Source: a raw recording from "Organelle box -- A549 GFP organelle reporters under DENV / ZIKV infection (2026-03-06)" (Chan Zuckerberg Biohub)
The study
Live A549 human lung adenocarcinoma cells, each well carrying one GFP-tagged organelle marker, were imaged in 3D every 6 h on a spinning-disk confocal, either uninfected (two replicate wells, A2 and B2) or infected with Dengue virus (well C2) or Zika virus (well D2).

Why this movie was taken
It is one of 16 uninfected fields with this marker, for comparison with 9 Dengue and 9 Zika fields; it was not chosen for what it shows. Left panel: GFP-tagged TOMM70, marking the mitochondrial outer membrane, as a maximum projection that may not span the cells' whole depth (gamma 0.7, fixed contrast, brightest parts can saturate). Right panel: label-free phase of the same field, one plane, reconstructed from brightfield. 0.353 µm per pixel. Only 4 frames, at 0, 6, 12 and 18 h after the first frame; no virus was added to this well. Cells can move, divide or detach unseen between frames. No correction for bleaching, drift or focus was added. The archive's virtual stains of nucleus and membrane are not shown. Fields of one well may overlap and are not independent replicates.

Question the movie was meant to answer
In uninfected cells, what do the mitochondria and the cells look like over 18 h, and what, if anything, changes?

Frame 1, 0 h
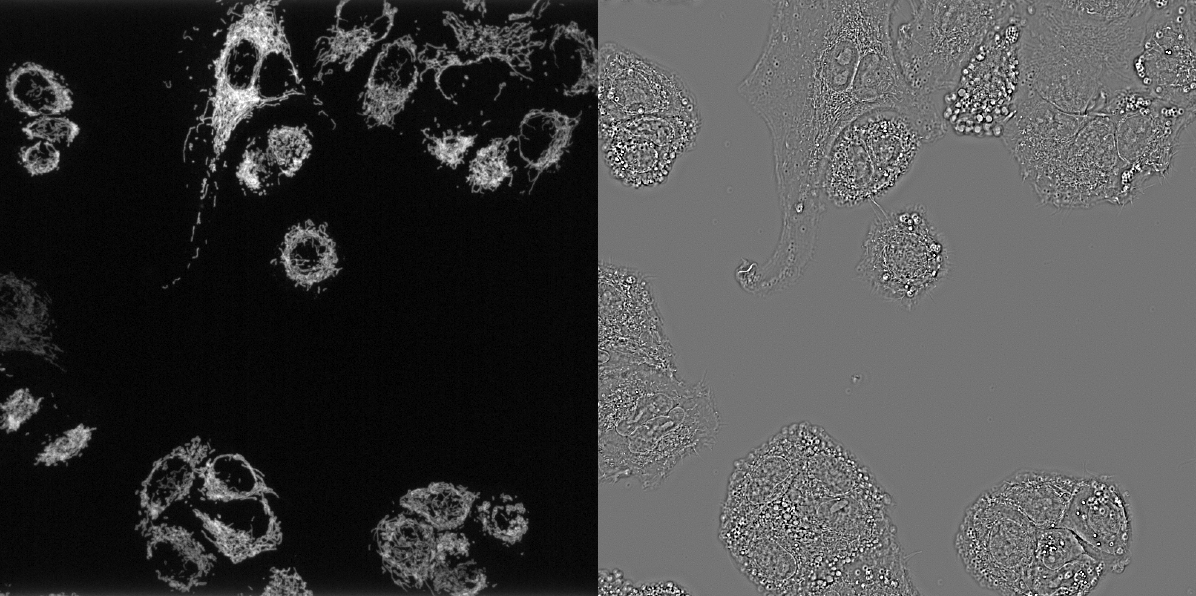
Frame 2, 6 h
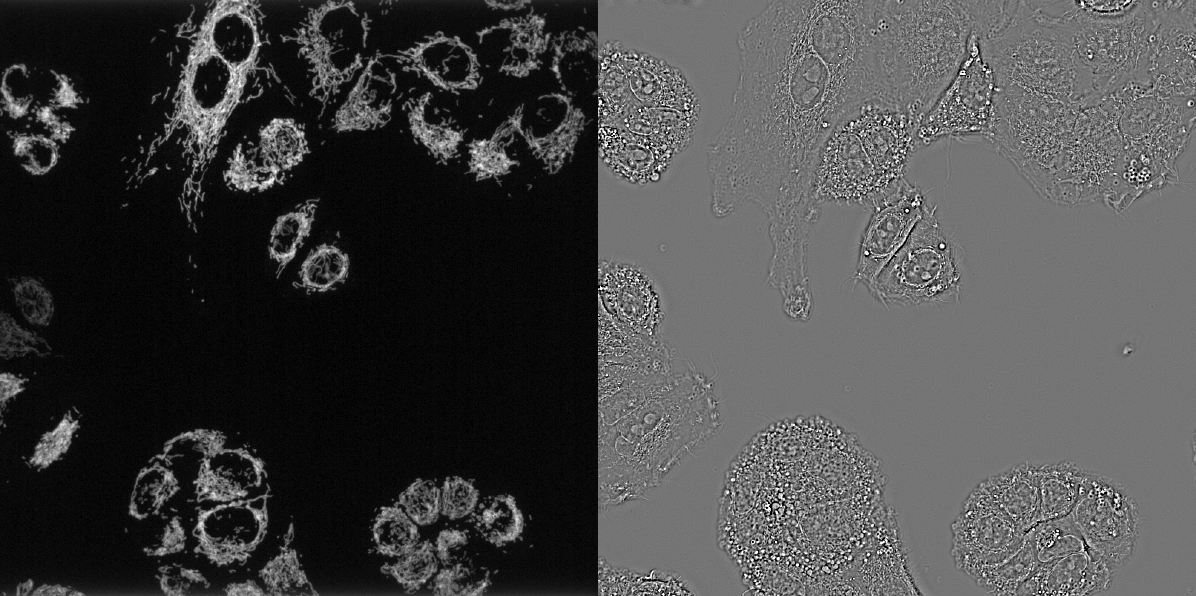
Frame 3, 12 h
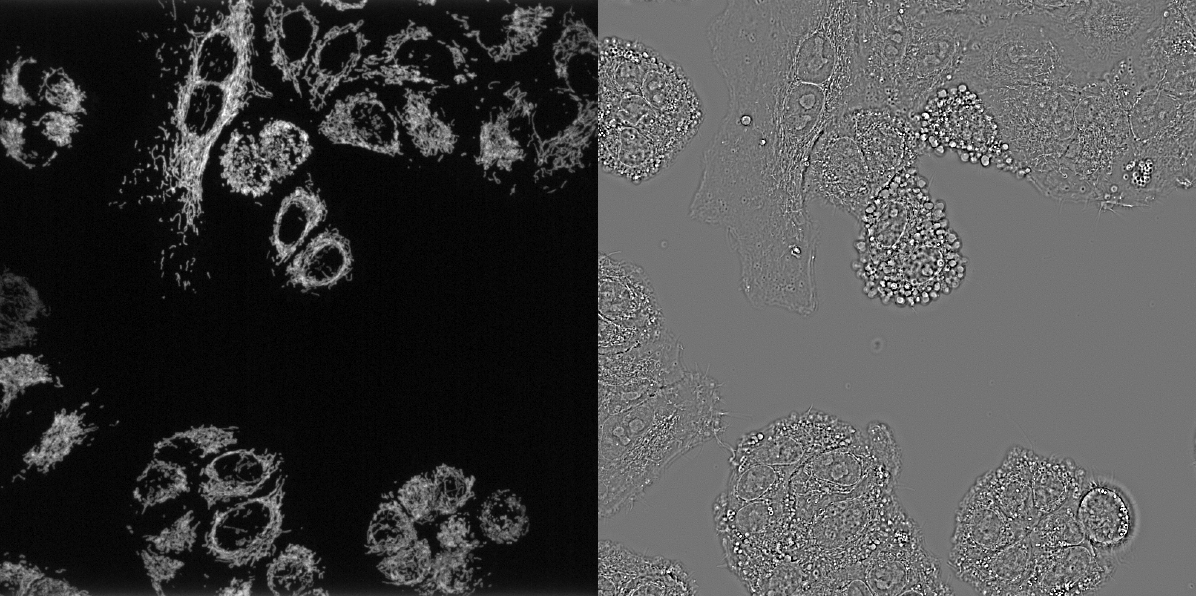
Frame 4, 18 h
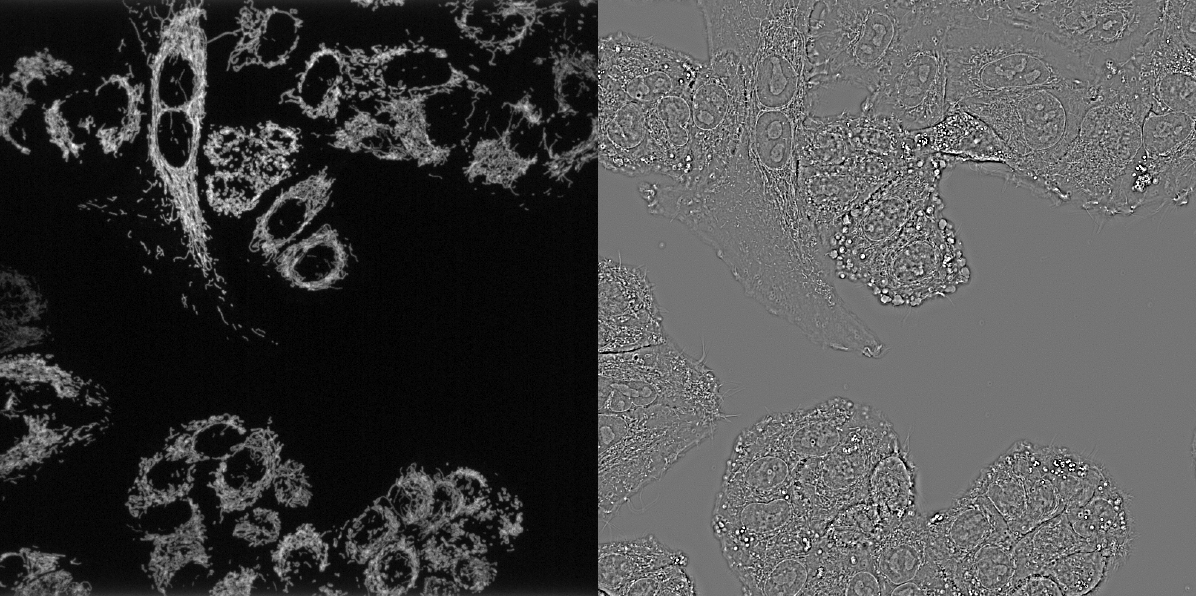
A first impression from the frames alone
One cell group keeps short, thick mitochondria before and after its probable division while touching neighbours keep long tubules. Seen: mitochondria here are crowded and partly short at 0 and 6 h. At 12 h they are clearly separate, short, thick pieces filling both cell bodies. At 18 h they are still short, although the patch now seems to hold more nuclear spaces. The tailed cell on one side and the solitary cell's presumed daughters on the other keep threads. Established: mitochondria fragment around G2/M in other cells and then re-fuse. Inference: G2/M fission alone fits poorly with a phenotype visible at two time points 6 h apart and hinted at earlier. The group may carry a lineage bias toward fission, a fusion defect or swelling, or it may respond to mechanical or metabolic conditions beside the tailed cell. Swelling with lowered membrane potential remains possible, since TOMM70 does not report function. In a virus comparison this uninfected state could be scored as infection.

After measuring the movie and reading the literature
One uninfected cell group keeps short mitochondria
In a dish of uninfected lung cancer cells, one small cell group had shorter mitochondria than the two cells or cell pairs beside it in all four pictures over 18 hours, with a probable but unseen cell division before the last picture; why is untested, and a second group in another field matched it only partly.

First, what could not be tested or came out against. No cell-cycle, potential or fusion marker exists here, divisions fall between frames, and the 3D stacks are not available, so cause is untested. The attempted repeat is only partial.

One cell group, beside the two-nucleus tailed cell, has shorter mitochondria than two neighbours at four of four frames. Crowded at 0 and 6 h, they are separate blunt pieces at 12 and 18 h, finally around four apparent nuclear spaces. Across four segmentation settings its branches are the shortest in 16 of 16 comparisons and its end points the most frequent in 15 of 16; a coarser filter reverses end points against the daughters at 18 h. Extra thickness is slight and inconsistent.

The data are a maximum projection, reduced in size. Overlaying rotated copies of a thread-bearing neighbour did not reach the group's end points at 0 and 12 h, but did at 6 and 18 h, and one of nine overlays reached its branch length at three frames. Projection may therefore contribute, though not obviously to the separate pieces seen by eye.

G2 fission is established and suits 12 h, before the probable division. It suits 0 h less well. Persistence after mitosis is known in some cells.

In another field of the same well, one cluster has short pieces with two nuclei at 0 h, is rounded at 6 h, and has four nuclei at 12 h. It has more end points than its right-hand neighbour in 16 of 16 comparisons, but shorter branches in 7 of 8 before and only 2 of 8 after division. So the full pattern repeats in none of three uninfected movies, partly in one; two lack the 12 h frame. Short pieces are visible in some cells of all five movies opened. Among overlapping windows the group is rather extreme at 0 and 12 h and unremarkable at 6 and 18 h.

The best account is ordinary A549 variation sharpened by G2/M fission (about 60%), inferred rather than shown. The nearest paper opened, PMC7993880, describes tubules beside short swollen mitochondria in untreated A549 cells, stable for over 4 h. What remains is one family, at 6 h steps, over a probable division. Lineage memory is possible but thinly supported (7%); a crude clustering test gave no signal.

For the virus comparison, short mitochondria in a single cell are not by themselves a sign of infection, since they occur in this uninfected group.

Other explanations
1) Cell cycle only: late-G2 fission at 12 h, incomplete re-fusion at 18 h, 0-6 h merely crowded. For: G2 fragmentation is published (PMC3542011), fragments can outlast mitosis in some cells, and in other3 branch length is no longer shorter after division. Against: the group is already the most broken-up at 0 h at 4 of 4 settings, and the lone cell's presumed daughters carry threads by 6 h. Needs a cell-cycle reporter and frequent frames; cannot be run. About 22%. 2) Projection or crowding. Overlaid rotated copies of the neighbour gave 38-49 end points per 100 µm, below the group's 60 at 0 and 12 h but overlapping its 48-51 at 6 and 18 h; branch length reached 1.76 µm in one of nine overlays, equal to or below the group at 6, 12 and 18 h. Could contribute at any frame; separate pieces by eye at 12-18 h speak against it as the whole. Needs the 3D stacks. About 13%. 3) Lineage fission bias, fusion defect, tailed-cell effect or depolarised swelling: about 5% together. Probable later division argues against severe damage; the other3 cluster has no tailed neighbour, but only partly repeats the pattern.

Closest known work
Nearest: PMC7993880 (opened at passages): untreated A549 contain tubular and swollen, near-spherical 'mito-bulbs'; S1 Fig caption says DMEM-adapted cells frequently feature short nearly-spherical mitochondria; bulbs persist over 4 h and most maintain respiration. Same: cell line, no treatment, coexisting forms, stability. Differs: matrix marker, large bulbs, about 4 h recordings; in the passages read no family was followed through division. Left as new: one group, and one partial case, followed at 6 h steps over 18 h with probable division. PMC3542011 (opened at passages): fragments in G2. PMC4441460 (opened at passages): fragmented from late G2 to mitotic exit. PMC8595210 (opened at passages): review; re-fusion by end of cytokinesis, with persistent fragments in differentiating cortical daughters and Bloom syndrome cells. PMC3001896 (not opened): variability of mitochondrial mass.

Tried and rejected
Component length failed because crowded pieces join. Distance-transform width is quantised; FWHM gave only a slight, inconsistent difference. Window ranking does not separate cells, so it shows neither uniqueness nor its absence firmly. Spatial autocorrelation found nothing at about 20-30 µm (0.05 end points, -0.07 branches) and had no positive control. An earlier reading that other3 fully repeats the pattern was dropped after measuring it: branches are not shorter at 12-18 h, and against thread-bearing cells lower in that field (not the same cells at every frame) it has more end points in 13 of 16 comparisons, failing in 3 of 4 at 12 h. Bleaching and saturation rejected. The Dengue cluster at upper left went from threads to short pieces by eye as its cell number seemed to rise, so the form can be acquired; not used as evidence about virus.

